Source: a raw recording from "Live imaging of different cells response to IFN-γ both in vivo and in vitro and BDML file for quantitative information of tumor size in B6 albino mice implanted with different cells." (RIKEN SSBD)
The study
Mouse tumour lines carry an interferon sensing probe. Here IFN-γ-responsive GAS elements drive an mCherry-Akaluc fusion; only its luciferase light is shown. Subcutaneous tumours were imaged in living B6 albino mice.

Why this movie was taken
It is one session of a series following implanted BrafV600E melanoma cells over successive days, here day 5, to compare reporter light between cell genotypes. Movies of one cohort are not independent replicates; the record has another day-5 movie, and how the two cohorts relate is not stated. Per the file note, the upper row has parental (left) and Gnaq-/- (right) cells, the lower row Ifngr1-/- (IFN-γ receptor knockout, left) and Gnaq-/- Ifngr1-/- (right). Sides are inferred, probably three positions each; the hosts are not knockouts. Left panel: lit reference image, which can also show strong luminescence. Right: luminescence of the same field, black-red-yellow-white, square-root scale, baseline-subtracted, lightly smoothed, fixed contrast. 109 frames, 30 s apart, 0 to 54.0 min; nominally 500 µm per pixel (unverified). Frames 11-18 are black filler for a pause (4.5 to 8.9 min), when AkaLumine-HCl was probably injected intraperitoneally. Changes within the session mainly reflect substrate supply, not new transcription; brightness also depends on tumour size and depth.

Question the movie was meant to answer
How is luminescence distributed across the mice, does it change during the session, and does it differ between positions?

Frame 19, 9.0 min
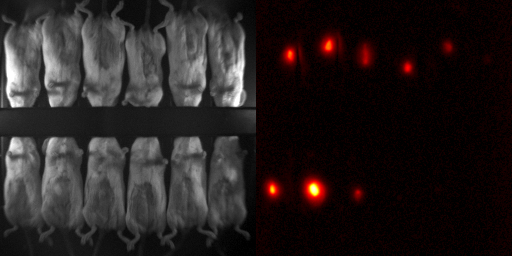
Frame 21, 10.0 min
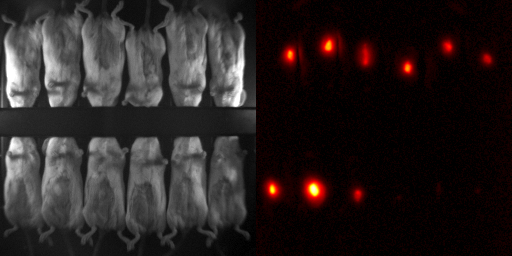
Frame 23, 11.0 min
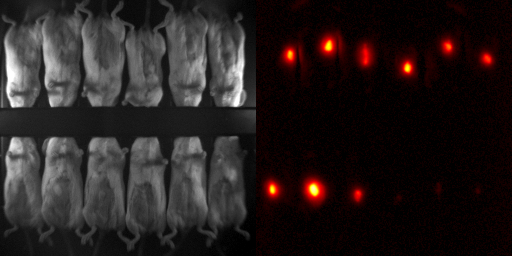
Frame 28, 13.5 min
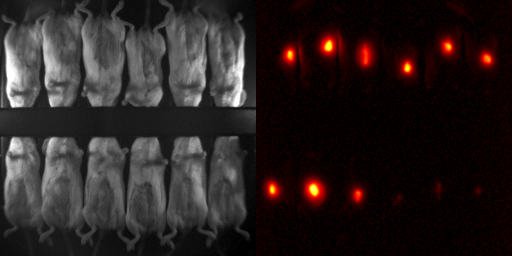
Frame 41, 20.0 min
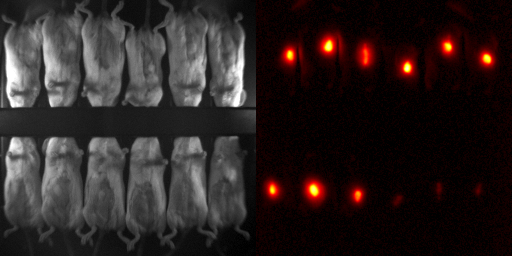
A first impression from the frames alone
Combined loss of Gαq and the receptor goes with very weak light, while either single loss leaves bright tumours. Frames: all three double-knockout foci stay more than tenfold weaker than every other tumour, even at their own maxima. Single Gnaq-/- and single Ifngr1-/- positions are bright. Knowledge: Akaluc light needs living cells, enzyme, substrate, ATP and oxygen. Inference: if genotype is the cause, the non-additive pattern could mean that receptor-independent reporter expression or cell survival in receptor-null cells depends on Gαq. A line with fewer reporter copies or poor engraftment would give the same pattern. Because the faintness recurs in other sessions of related cohorts, it points to something stable in the line or the position.

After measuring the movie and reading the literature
Double-knockout tumours glow faintly, as published
Melanoma implants lacking both Gαq and the interferon-gamma receptor gave the least reporter light in all six sessions measured, as the source paper already reports, but the apparent extra effect of losing both was seen only in the July mice (3 of 6 sessions) and its cause is untested.

What speaks against the claim first. The proposed Gαq-by-receptor synergy appears in 3 of 3 July sessions, which are one cohort, and is not resolved in 3 of 3 May sessions. The tests that could show cause (second clones, Gnaq rescue, cell counts, shuffled positions) are absent from the movies.

The observation itself holds. On July day 5 the three double-knockout positions peak at 0.94, 0.65 and 0.53 units, against 19.5 to 75.9 for the other nine tumours. All nine exceed the brightest double more than tenfold. The foci stand well above empty apertures and follow time courses like the bright tumours. Late substrate and saturation do not explain it. The movie is an 8-bit, smoothed, baseline-subtracted rendering: an unseen display floor of 0.5% would cut the smallest gap from 21 to 8.9, so the ranking is safe but the exact fold is not.

Across six sessions the doubles have the lowest group mean in 6 of 6, are below every other tumour in 5 of 6, and are tenfold below every other tumour in 2 of 6. On May day 7 one Ifngr1-/- tumour falls within their range. These are at most two independent repeats.

Departure from independent effects is 17-, 65- and 141-fold in July and 1.5-, 1.6- and 2.5-fold in May, each May value within one standard error of none. With three mice per group May cannot exclude interactions of several-fold, but on day 5 it differs clearly from July. May single-knockout tumours are already several-fold below parental, so 'either single loss leaves bright tumours' is mainly a July statement.

The record names no paper, but the experiment is Tanaka et al. 2021, PMC10511040. It reports Gnaq-/- tumours markedly brighter than doubles and, by caption, plots light and volume of all four genotypes from day 3 to day 7 (Fig. 4A, B; not viewed). It asks why Ifngr1-/- cells show higher GAS activity than doubles in flow cytometry and suggests other JAK-STAT cytokines. It warns that volume affects light and notes a weaker constitutive reference in the doubles. Knockouts came from single-cell cloning.

My reading, inferred: the implants combine low reporter activity per cell with fewer, smaller or partly silenced cells. The deficit at July day 2 and its widening by day 6 fit a clone property plus poorer growth. Related prostaglandin-deficient tumours of this line are restrained early by host interferon signalling (PMC4597191), which makes poor growth plausible but is a different gene. Position is confounded with genotype here; the published per-cell difference makes it an unlikely main cause.

The faintness is published. What remains is a cohort-dependent interaction, which weakens the proposed synergy.

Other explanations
1. Few or poorly surviving cells, or smaller tumours (contributor, about 65%). For: the July gap widens from day 2 to 6; the paper says volume would affect the light; prostaglandin-deficient BrafV600E tumours are restrained early by host type I interferon signalling (PMC4597191; a different gene). Against as sole cause: per-cell mCherry/Turquoise-GL is also low. Untested here: no cell count.
2. Clone-specific low basal GAS output or transgene silencing (contributor, about 50%). For: single-cell cloning, deficit by day 2, low Turquoise-GL. Against low copy number alone: cells were sorted to equal Turquoise-GL before injection. Untested: second clone.
3. Receptor-independent JAK-STAT input differing between Ifngr1-/- and double, the authors' suggestion (about 30%). For: per-cell difference by flow. Against: their expectation of cytokine-rich Gnaq-null tumours points the other way. Untested: rescue.
4. Position or optics (under 5% as main cause). Doubles are always lower right in 6 of 6 sessions, so position is fully confounded here. Against: bright tumours above them in the same columns, and the paper's off-imager per-cell difference.
5. Substrate delivery (under 3%). Against: own maxima and summed light agree, and it repeats over days.
6. Display or noise (under 2% for the ranking). A hidden display floor could inflate the fold but not the order.

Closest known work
Nearest: PMC10511040 (opened), the same experiment. Same: double far below Gnaq-/-; per-cell activity below Ifngr1-/-; volume confound. Left as new: only that the interaction is strong in July and unresolved in May; the text read does not test this.
PMC4597191, Zelenay 2015 (opened; passages read): BrafV600E melanoma cells lacking COX give more IFN-γ mRNA and interferon signature, and grow faster early on in Ifnar1-/- hosts. Background for prostaglandin loss and poor growth; in the passages read, no Gnaq or receptor double knockout and no GAS reporter.
Konishi 2021 Cancer Res (cited in PMC10511040; not found in my search, not opened): Gnaq-/- BrafV600E cells, PGE2, immune evasion.
PMC11169258 (abstract only): luciferase immunogenicity can shrink tumours; a lead only.

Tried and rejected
Rejected as causes of the faint ranking: noise (empty apertures), late substrate (own maxima and summed light), saturation (at most 16 pixels per frame, 38 in early July day 6; it would understate the gap), aperture size, colour inversion, display floor (lowers the fold only).
Measurements against the finding: tenfold separation from every tumour in 2 of 6 sessions only; on May day 7 one Ifngr1-/- position (0.41) lies within the double range (0.29-0.53); no resolved interaction in May (3 of 3); with a 0.5% display floor this movie's smallest gap is 8.9x.
Correction: July day 6 has an empty upper bay that my first table counted as a Gnaq-/- mouse; removed in checks. Searches 16, 19, 20, 23, 25 gave no closer paper.
Not possible: cell-number normalisation, second clone, rescue, shuffled positions.

